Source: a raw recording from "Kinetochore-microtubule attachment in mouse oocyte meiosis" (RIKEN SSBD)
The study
The authors ask how the stability of kinetochore-microtubule attachments is regulated in space and time during meiosis I in mouse oocytes, looking at Aurora B/C kinase, the phosphatase PP2A-B56, BubR1, Cdk1 and bivalent stretching.

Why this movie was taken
It is one of a set of oocytes expressing mNeonGreen-Nsl1, PP2A-B56ε-mNeonGreen or the fusion PP2A-B56ε-mNeonGreen-Nsl1. Nsl1 is a kinetochore protein, so the fusion is presumably meant to place the phosphatase at kinetochores, with the others as comparisons. The file name lists mNeonGreen-Nsl1 and the B56ε-Nsl1 fusion; which one this oocyte had is not recorded. Left: fluorescence, maximum projection of 17 confocal planes 1.5 µm apart; green is the mNeonGreen construct, magenta is H2B-mCherry (chromosomes). Right: transmitted light, middle plane only. Field 30 µm, 0.068 µm per pixel; 60 frames about 15.1 min apart, 0 to 891.4 min. The stage at time 0 and any treatment are not stated. Three frames are missing and black. Whole-field jumps are probably microscope re-centring. Smoothed, gamma 0.8, fixed contrast per channel for this movie, bleaching uncorrected; depth is lost in the projection.

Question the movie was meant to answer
Where is the green protein relative to the chromosomes over time, and how do the chromosomes behave in an oocyte expressing it?

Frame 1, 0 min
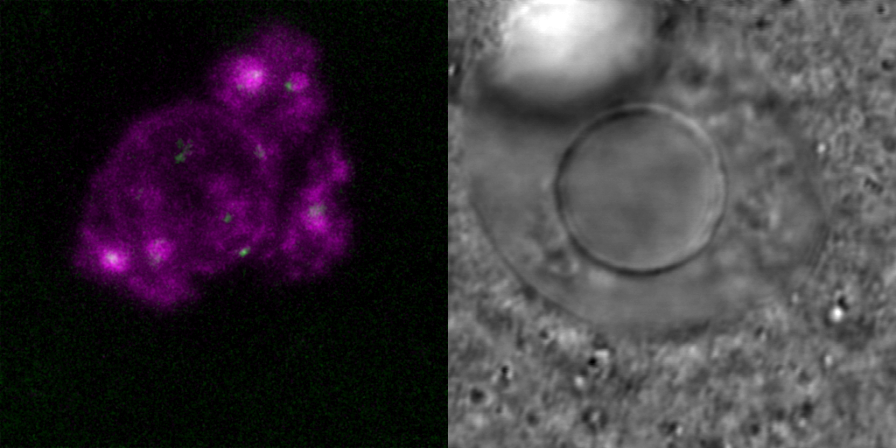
This is a fully grown mouse oocyte still in prophase I arrest, with its nucleus (the germinal vesicle) intact: transmitted light shows a smooth nuclear boundary enclosing one large, round nucleolus about 11 µm across. H2B-mCherry shows homologous chromosomes not yet condensed into separate bivalents. Their chromatin spreads as a diffuse shell over the nucleolus and as clumps beside it, and the brightest spots are probably chromocentres, where pericentromeric heterochromatin of several chromosomes clusters.

The mNeonGreen construct sits in a few small patches, some on or beside these bright spots and others over the nucleolus with little dense chromatin. Centromeres gathered in clusters, some on the nucleolar surface, would explain this, but projection hides depth. The signal does not tell us whether this is Nsl1 alone or the phosphatase fusion.

In mouse oocytes generally, rising Cdk1 activity dissolves the envelope, 20 bivalents condense, and a spindle assembles and pulls homologous kinetochores toward opposite poles. Aurora B/C destabilises microtubule attachments, while PP2A-B56, recruited through BubR1, counteracts it, so attachments normally stabilise gradually over hours. If this oocyte carries the fusion, the test is whether extra kinetochore phosphatase alters that timing, and so alignment and segregation. No spindle attachment can exist while the envelope stands.

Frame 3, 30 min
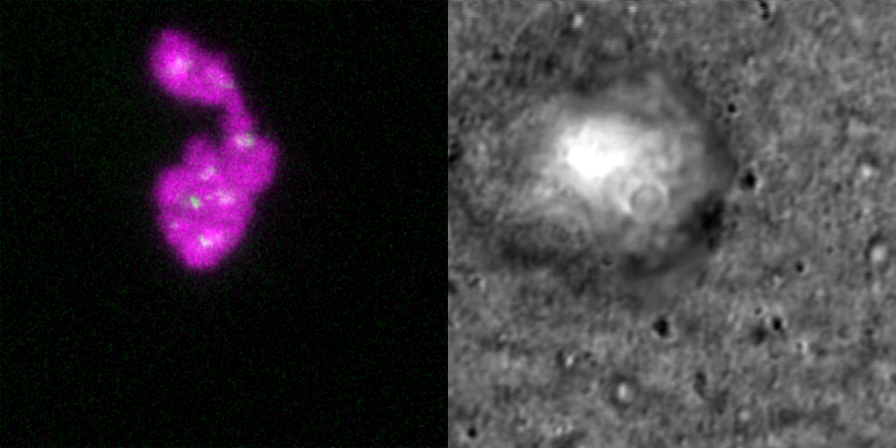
The oocyte has resumed meiosis: its nuclear envelope broke down between 15 and 30 min. At 15 min the smooth boundary and large nucleolus still stood, although the chromatin was already drawing closer to the nucleolus. By 30 min both are gone. The bright glare over the region comes from a refractile round body that already lay beside the nucleus at 0 min, so it is not a product of breakdown. Rising Cdk1 activity probably drove the breakdown by phosphorylating lamins, nuclear pore proteins and nucleolar components. The small ring left there could be a nucleolar remnant or a vesicle.

Without the nucleolus to drape over, the chromatin has collapsed into a compact mass with a narrow tail. H2B-mCherry brightens probably because the same histones now occupy less volume as condensation proceeds. Individual bivalents cannot yet be resolved.

The mNeonGreen construct stays in discrete foci on the chromatin, consistent with centromeres that remain clustered. Microtubules can now reach the kinetochores, but they are unlabelled, so attachment cannot be judged. The meiotic clock therefore starts at roughly 15–30 min.

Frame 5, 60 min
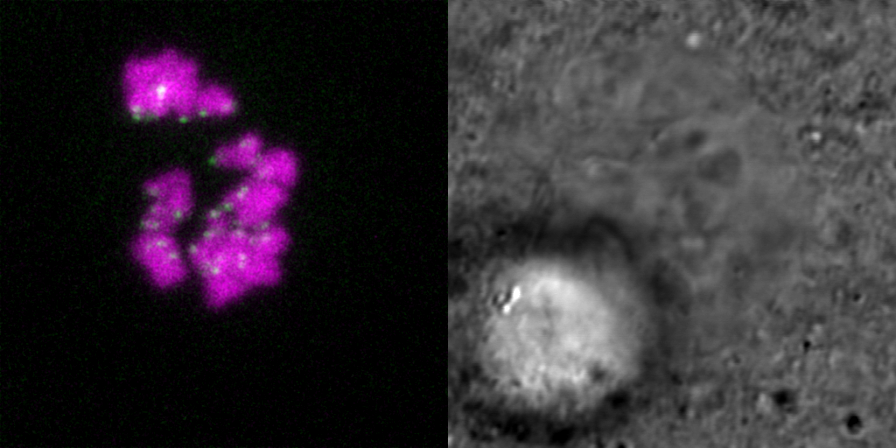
The chromosomes are individualising and spreading apart, about 30–45 min after envelope breakdown. The tail separated from the main chromatin mass by 45 min, and by 60 min that mass had opened into lobed groups around a gap. The lobes are probably condensed bivalents still touching.

The centromere clusters are also dispersing: the mNeonGreen construct now marks many small, separate foci, as expected for individual kinetochores. Many foci line the chromatin edges facing the gap, while bulkier chromatin lies outside. In mouse oocytes generally, microtubules growing among the chromosomes push the arms outward while kinetochores face inward, forming a belt around the early spindle. This arrangement fits that stage, but microtubules are unlabelled and stable attachment cannot be inferred.

Transmitted light shows a smooth, organelle-poor zone, probably the assembling spindle region. The round, roughly 10 µm refractile body beside it contains no H2B and was already next to the nucleus before breakdown, so it is not part of the spindle; it is probably an oil droplet left by injection of the construct, though a vacuole is possible.

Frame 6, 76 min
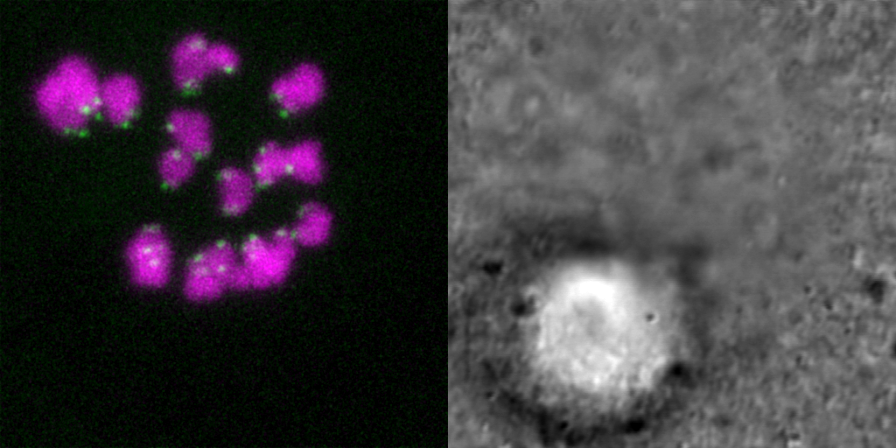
The chromosomes have now separated into roughly a dozen compact bodies, about 45–60 min after envelope breakdown. The joined masses of 60 min have broken up into single bivalents and small touching groups, fewer than the expected 20, and the set has widened from roughly 12 to 20 µm in one direction. Ongoing condensation and microtubule forces on the arms probably drive this.

The mNeonGreen foci remain on the chromatin, and on the outer bivalents most lie on the side facing the middle. This strengthens the prometaphase belt reading: arms outward, kinetochores toward the forming spindle. A few bivalents nearer the middle carry foci at opposite ends, probably paired homologous kinetochores beginning to face apart. Projection could mimic this, and it does not show that the attachments are stable or bioriented.

No common plate or spindle axis is evident. The H2B-free round body persists beside the chromosomes.

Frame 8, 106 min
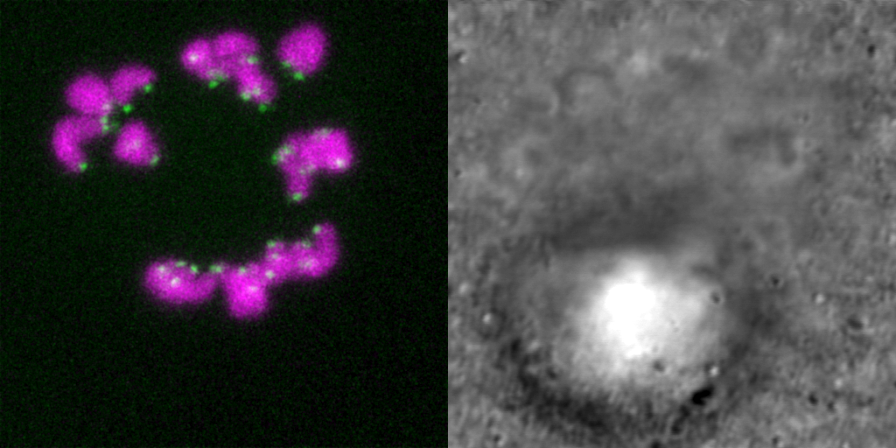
The bivalents have arranged themselves into a ring, completing the prometaphase belt about 75-90 min after envelope breakdown. Most of the rearrangement happened by 91 min, when the bivalents nearest the middle moved out to join those at the edge. By 106 min they surround a chromosome-free centre roughly 8-12 µm across. Because the projection includes depth, a closed shell would have filled that centre, so this is probably a belt viewed roughly along its axis. Growing microtubules probably push the arms outward, though they are unlabelled.

The mNeonGreen foci stay on the chromatin, mostly along the ring's inner edge, where kinetochores would meet the spindle. Several bivalents look bent, with foci at both inward-facing tips, which favours lateral or unsettled contacts over stable biorientation. The opposed foci I noted on central bivalents at 76 min therefore need not have meant progress toward biorientation, since those bivalents then moved outward. Belt formation looks ordinary and does not identify the construct.

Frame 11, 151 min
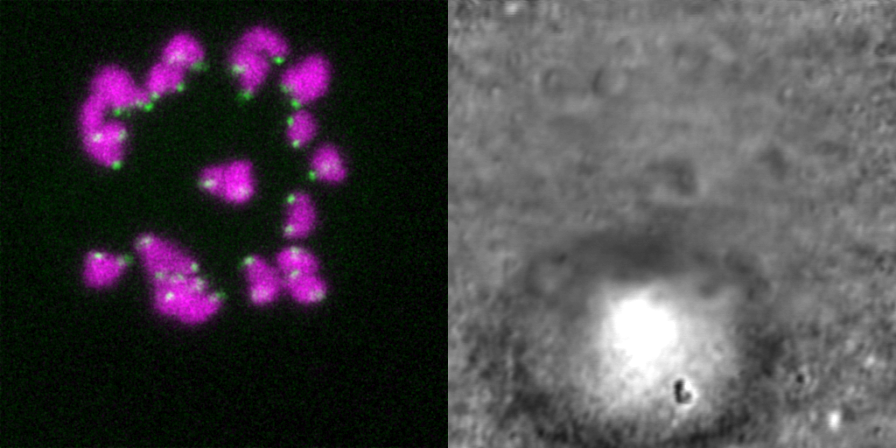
The prometaphase belt persists and fills in more evenly, about 2 h after envelope breakdown. Clumped bivalents loosen, several now standing singly along one side and closing gaps, so calling the belt complete at 106 min was premature. No plate has formed.

One bivalent breaks ranks: it leaves the belt after 121 min and moves roughly 5-6 µm inward, nearly to the centre by 151 min. Its tapered tip carries an mNeonGreen focus and leads, while the bulk of its chromatin trails. This suggests a kinetochore being pulled along microtubules, perhaps sliding laterally or attached toward one pole; projection cannot show whether it lies within the belt or above or below it.

Elsewhere the foci still line the inner edge. Several single bivalents hold two foci side by side along the ring. If the spindle axis runs along our view, bioriented partners would overlap instead, so attachments probably remain unsettled. This is ordinary for this stage and does not identify the construct.

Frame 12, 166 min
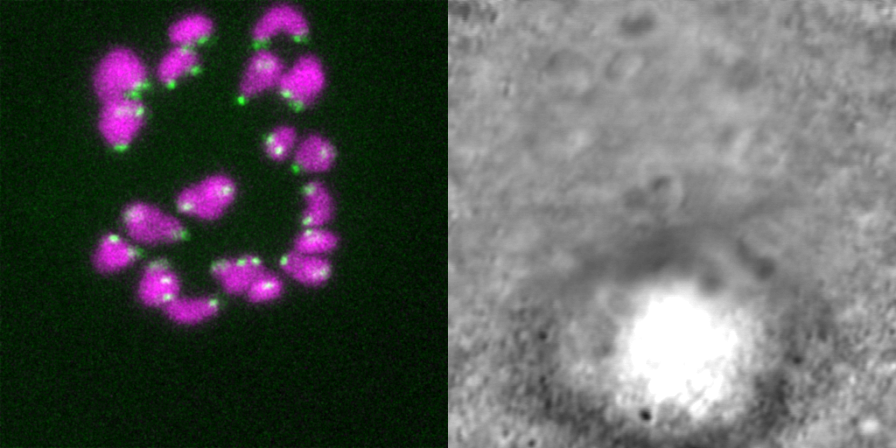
The belt is still resolving into individual bivalents, with no plate yet. The large clump on the belt's lower left came apart, and a bivalent that probably came from it now lies farther inward. I count roughly 18-19 bodies, close to the expected 20, with some still touching.

The inward-displaced bivalent spans about 4 µm between a tapered tip, whose mNeonGreen focus points toward the belt's centre, and a fainter focus at its blunt end. Another tapers toward a single inward focus opposite, so kinetochores are probably pulling chromatin along microtubules at several places. The earlier central bivalent shifted only about 2 µm and now shows clear foci at opposite ends, slightly farther apart. Stretching or rotation could explain that, so it is not proof of biorientation.

A nearby horseshoe-shaped bivalent keeps both foci inward, suggesting its attachments are not yet bioriented. The bivalents thus differ in progress, without identifying the construct.

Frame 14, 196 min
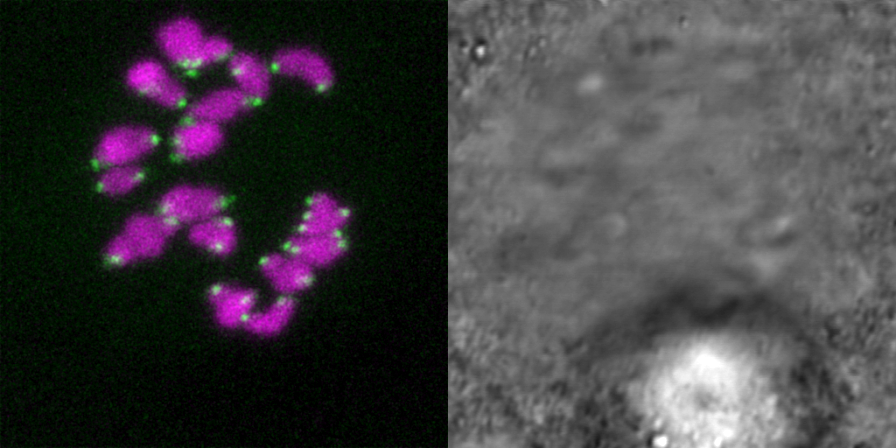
The oocyte is moving from a prometaphase belt toward a bipolar arrangement, roughly 165-180 min after envelope breakdown. The belt has opened on one side, and its bivalents are regrouping into a long, uneven band on the other side and a separate compact stack. In the stack, several bivalents lie side by side, with mNeonGreen foci in two facing rows, roughly 3-4 µm apart. Two neighbours across the gap also lie parallel, with foci at opposite tips. Homologous kinetochores are probably being pulled toward opposing poles as unlabelled microtubules sort into a bipolar spindle.

The alignment is local: other bivalents tilt differently, and some keep both foci on one side. The curved bivalent at the belt's edge has straightened somewhat, while the earlier central bivalent has joined the neighbouring group. No common plate exists. The in-plane pairing makes my earlier suggestion of a spindle axis along our view less likely. Opposed foci suggest tension, but cannot prove stable attachment or identify the construct.

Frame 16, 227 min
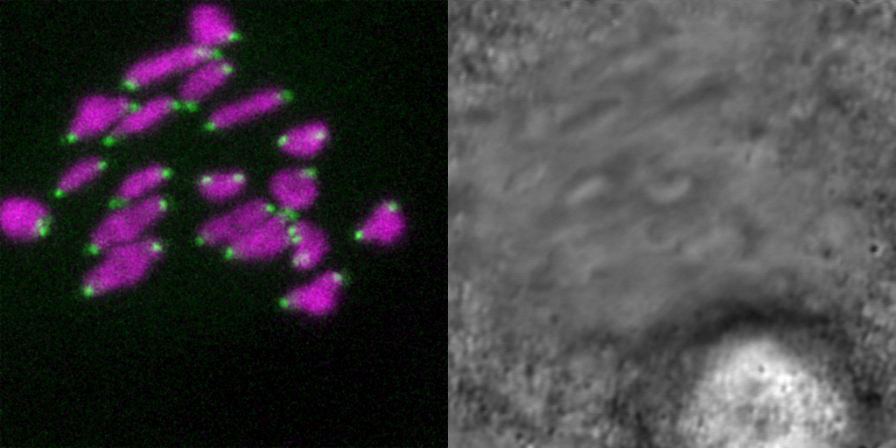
The oocyte now has a shared spindle axis, about 3.3-3.5 h after envelope breakdown: most bivalents lie roughly parallel, with mNeonGreen foci at opposite tips. By 212 min this order had spread along one side while the stack still formed a tight clump; by 227 min the clump had opened, so its two facing rows at 196 min were not yet a lasting arrangement.

Several bivalents are now slender, their foci about 5.5-6 µm apart, compared with about 3-4 µm in the earlier stack. Kinetochores at or just beyond the chromatin tips suggest poleward pulling resisted by chiasmata and cohesin, so many bivalents are probably bioriented, although attachment stability remains untested.

Congression lags behind: the bivalents remain scattered along the axis without a plate. One outlying bivalent holds both foci on its inward side, so it is probably not bioriented. Stretching alone cannot distinguish Nsl1 from the phosphatase fusion.

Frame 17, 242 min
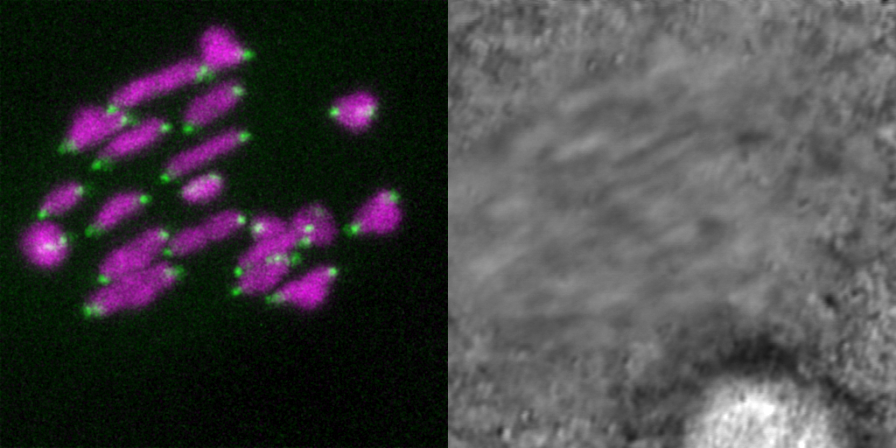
The bivalents keep their shared axis but still slide along it, about 3.5-3.75 h after envelope breakdown, so orientation has not yet brought congression. One compact bivalent broke away toward one end of the spindle region: its distance from a slender neighbour grew from about 4 to 10 µm, as that neighbour moved the opposite way, toward the main group. The compact bivalent's mNeonGreen foci remain only about 2.5 µm apart, so it is probably being pulled unevenly or carried laterally rather than under balanced tension.

The slender bivalents stay stretched, with tip-to-tip foci now about 6-6.5 µm apart in the longest two, slightly more than before. Their continuing movement suggests that they can be under tension while poleward forces still adjust.

The far outlier moved nearer the others but still shows its foci close together. Faint streaks parallel to the bivalents in transmitted light fit spindle fibres, though some may be chromosomes. Bivalents still span over 20 µm along the axis, with no plate.

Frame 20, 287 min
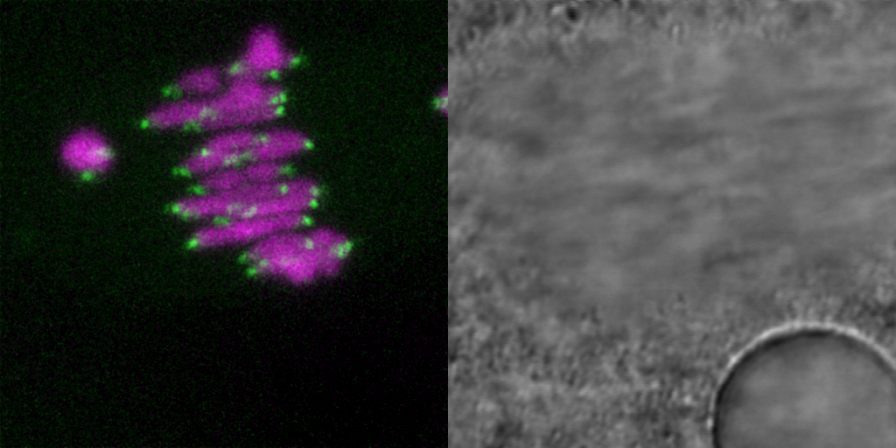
The bivalents have congressed into a loose metaphase plate, about 4.3-4.5 h after envelope breakdown, so shared orientation is now followed by alignment. At 257 min they still formed offset groups along the axis; by 272 min these were converging, and by 287 min most lay side by side in a band about 17 µm across. Their outer mNeonGreen foci form ragged rows facing opposite poles. Kinetochores midway through the band suggest staggered, overlapping bivalents, so balanced poleward pulling is probably still centring them. The chromosomes and transmitted-light streaks turned together, suggesting that the whole spindle rotated.

Two bivalents are left out, centred roughly 11-13 µm from the plate's midline on opposite sides and so probably nearer the poles; the rounded one lies only a few micrometres beyond the nearest kinetochores of the plate. It was left behind when its slender neighbour joined the plate; both its foci face inward or sideways, so it is probably not bioriented. The other, the compact bivalent of 242 min, is now mostly outside the field. Incomplete congression fits faulty attachment but does not identify the construct.

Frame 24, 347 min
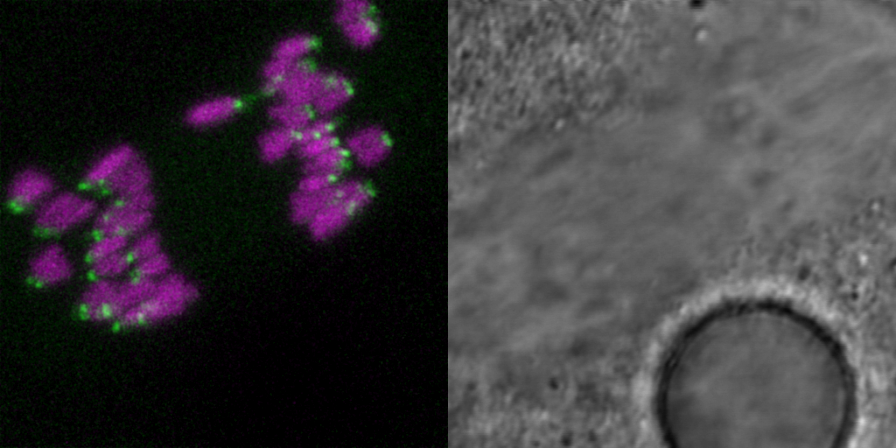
The oocyte has entered anaphase I, roughly 5-5.5 h after envelope breakdown: between 332 and 347 min the homologues separated into two groups now about 15 µm apart. The APC/C has probably released separase, which cleaves arm cohesin. The mNeonGreen foci stay on the chromosomes and lead toward the poles, while the arms trail.

Until 332 min the plate stayed ragged, with some bivalents overlapping or end to end along the axis. The rounded outlier drew up to the plate's edge. The compact outlier, if it is the one re-entering the field, had stretched along the axis with foci at opposite ends, so by then its main fault was position, not orientation.

Anaphase therefore began with incomplete alignment. One chromosome now lags, its focus turned toward the nearer group, perhaps a homologue from the rounded outlier crossing the spindle. In mouse oocytes generally anaphase often comes later, so excess kinetochore phosphatase easing checkpoint silencing is possible but unproven.

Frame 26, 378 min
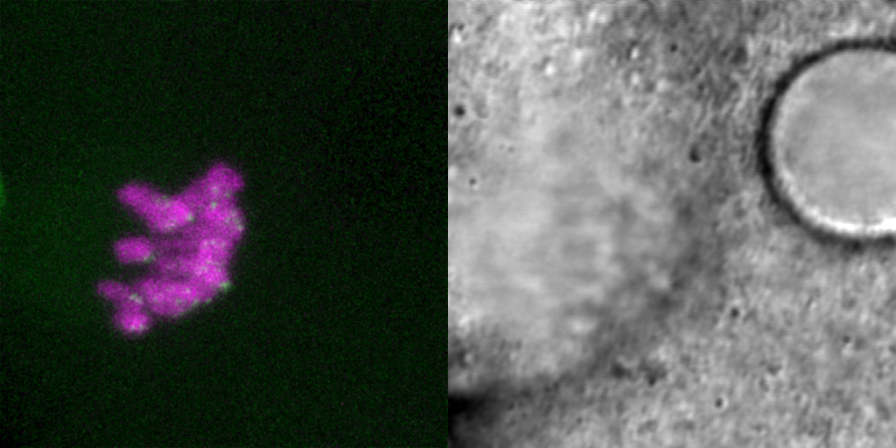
The oocyte is moving from anaphase I into telophase and building a central spindle, about 5.5-6 h after envelope breakdown. At 363 min bright, streaky mNeonGreen patches without H2B form an array at least 14 µm wide across the spindle, beyond the trailing arms and roughly 13-15 µm behind the chromosomes. This place and width fit the midzone, where overlapping microtubules bundle between the separating sets; an aggregate is less likely. B56 works with KIF4A at the anaphase central spindle in other cells (PMC7108865), so the phosphatase fusion would suit this signal, but it does not prove the construct.

I take the set in view to be the one the lagging chromosome faced. By 363 min the laggard's gap had closed and an elongated body, probably the laggard beside a neighbour, lay against this set, so lagging was probably slow poleward movement. By 378 min the set is tighter, shortened from about 15 to 12 µm, with a few arms trailing.

Kinetochore foci faded sharply by 363 min while H2B-mCherry stayed strong, so bleaching alone is unlikely; kinetochores are probably losing the construct as Cdk1 activity falls. Granular cytoplasm and the refractile droplet on the poleward side suggest that this set stays in the egg, but polar body extrusion cannot be confirmed.

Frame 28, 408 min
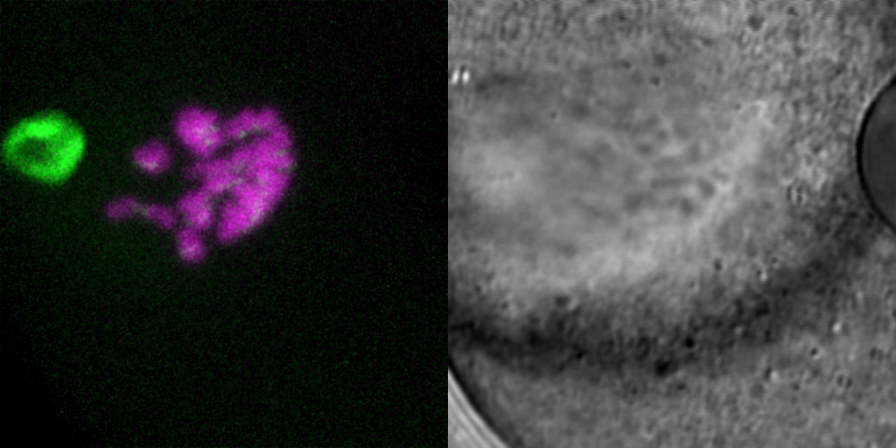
The central spindle has probably compacted into a midbody ring as cytokinesis proceeds, about 6.3-6.6 h after envelope breakdown. The streaky mNeonGreen array at least 14 µm wide at 363 min is, from 393 min, replaced by a single rounded, hollow body about 5-5.5 µm across, still on the trailing side of the chromosomes. In mouse oocytes other central-spindle proteins likewise pass from the anaphase midzone to the midbody (PMC10654508). A dark rim curving beside the smooth region may be membrane seen out of focus, but no furrow is resolved, so polar body extrusion is likely rather than confirmed.

The retained chromosome set is loosening rather than closing into a nucleus. It lengthened from roughly 10 to 13 µm along the old spindle axis, reversing part of the earlier tightening. The chromosomes stay condensed, fitting the direct passage into meiosis II known in oocytes, though no new spindle can be judged.

Two trailing bodies have pulled clear of the main crescent. One is a dumbbell about 4.5 µm long with a faint mNeonGreen focus near its middle. It probably comprises two sister chromatids with arms splayed but centromeres still joined, as expected when centromeric cohesin survives anaphase I. Kinetochore foci remain weak.

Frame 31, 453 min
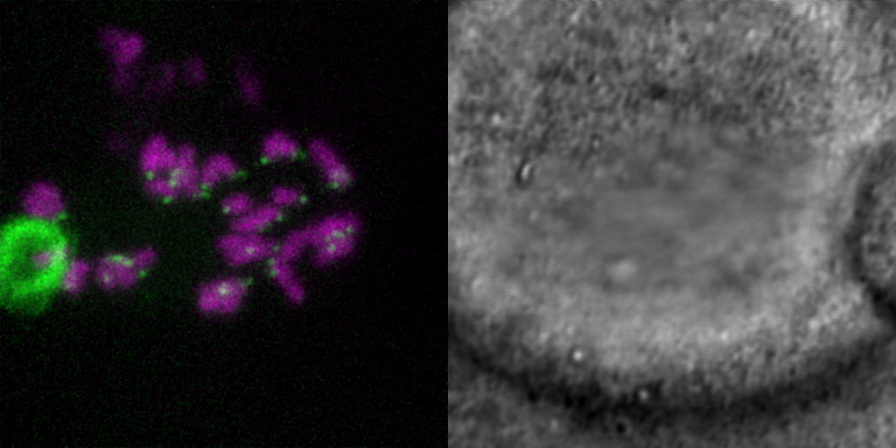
The oocyte is now in an early, prometaphase-like stage of meiosis II, about 7-7.3 h after envelope breakdown, with no intervening nucleus. From 423 min onward the mNeonGreen foci returned, and by 453 min they are sharp and numerous. This reversal argues against bleaching and supports kinetochores reloading the construct, probably as Cdk1 activity rises again; a Cdk1 sensor in mouse oocytes shows the same fall at anaphase I and rise into meiosis II (PMC12214816).

The retained set has opened from a 13 µm crescent into mostly separate condensed chromosomes spread over about 22 µm. Several carry two closely spaced foci, as expected for sister kinetochores, and some in one row have foci facing the gap inside the group. Unlabelled microtubules are probably spreading them around a new spindle, and transmitted light shows a smooth, faintly streaked zone, but there is no plate.

Faint H2B bodies without visible foci, appearing at 453 min beyond this set, may be the sister set or deeper chromosomes of this one, near the edge of the imaged depth. Polar body extrusion remains unconfirmed.

The hollow H2B-free body appears up to about 6-7 µm across at 438-453 min, but it was cut by the field edge before and its tilt may have changed, so this does not argue against a midbody remnant. Chromosomes overlapping it may only be superimposed.

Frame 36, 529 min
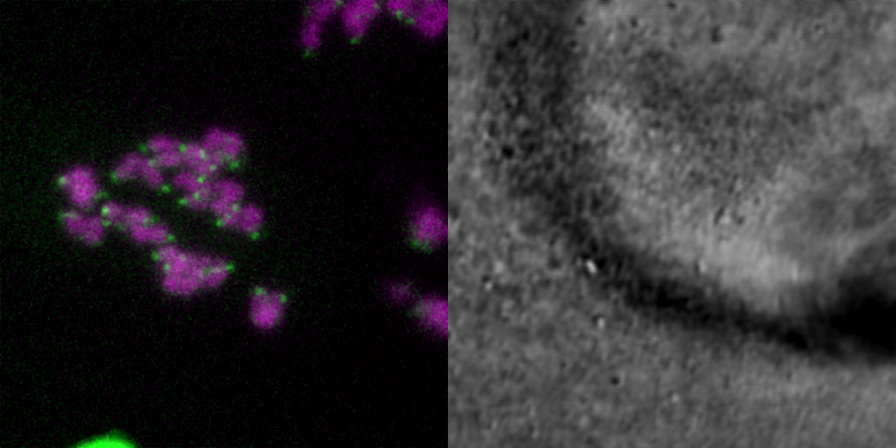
The retained chromosomes are sorting onto a bipolar meiosis II spindle and starting to congress, about 8.3-8.6 h after envelope breakdown. By 468 min many are separate and roughly parallel, with mNeonGreen foci at opposite ends. These are probably sister kinetochores pulled toward opposing poles and resisted by centromeric cohesin. Parallel streaks at 483 min fit unlabelled spindle fibres. Orientation again preceded congression: the main group gathered mostly between 483 and 499 min, narrowing from about 25 to 14-15 µm, then tilted together by 529 min, so the spindle probably turned.

No plate has formed. A chromosome about 5 µm away keeps both foci on one side, so it is probably not bioriented.

Other condensed chromosomes beyond this group now show clear foci. They are probably the sister set, but polar body extrusion remains unconfirmed.

The hollow H2B-free body, about 5 µm wide at 499 min, has parted from the chromosomes and lies outside the rim of the large rounded region before leaving the field. A midbody remnant would be left behind at the cell boundary like this while the new spindle forms elsewhere, so its departure fits that reading, though the boundary itself is not resolved.

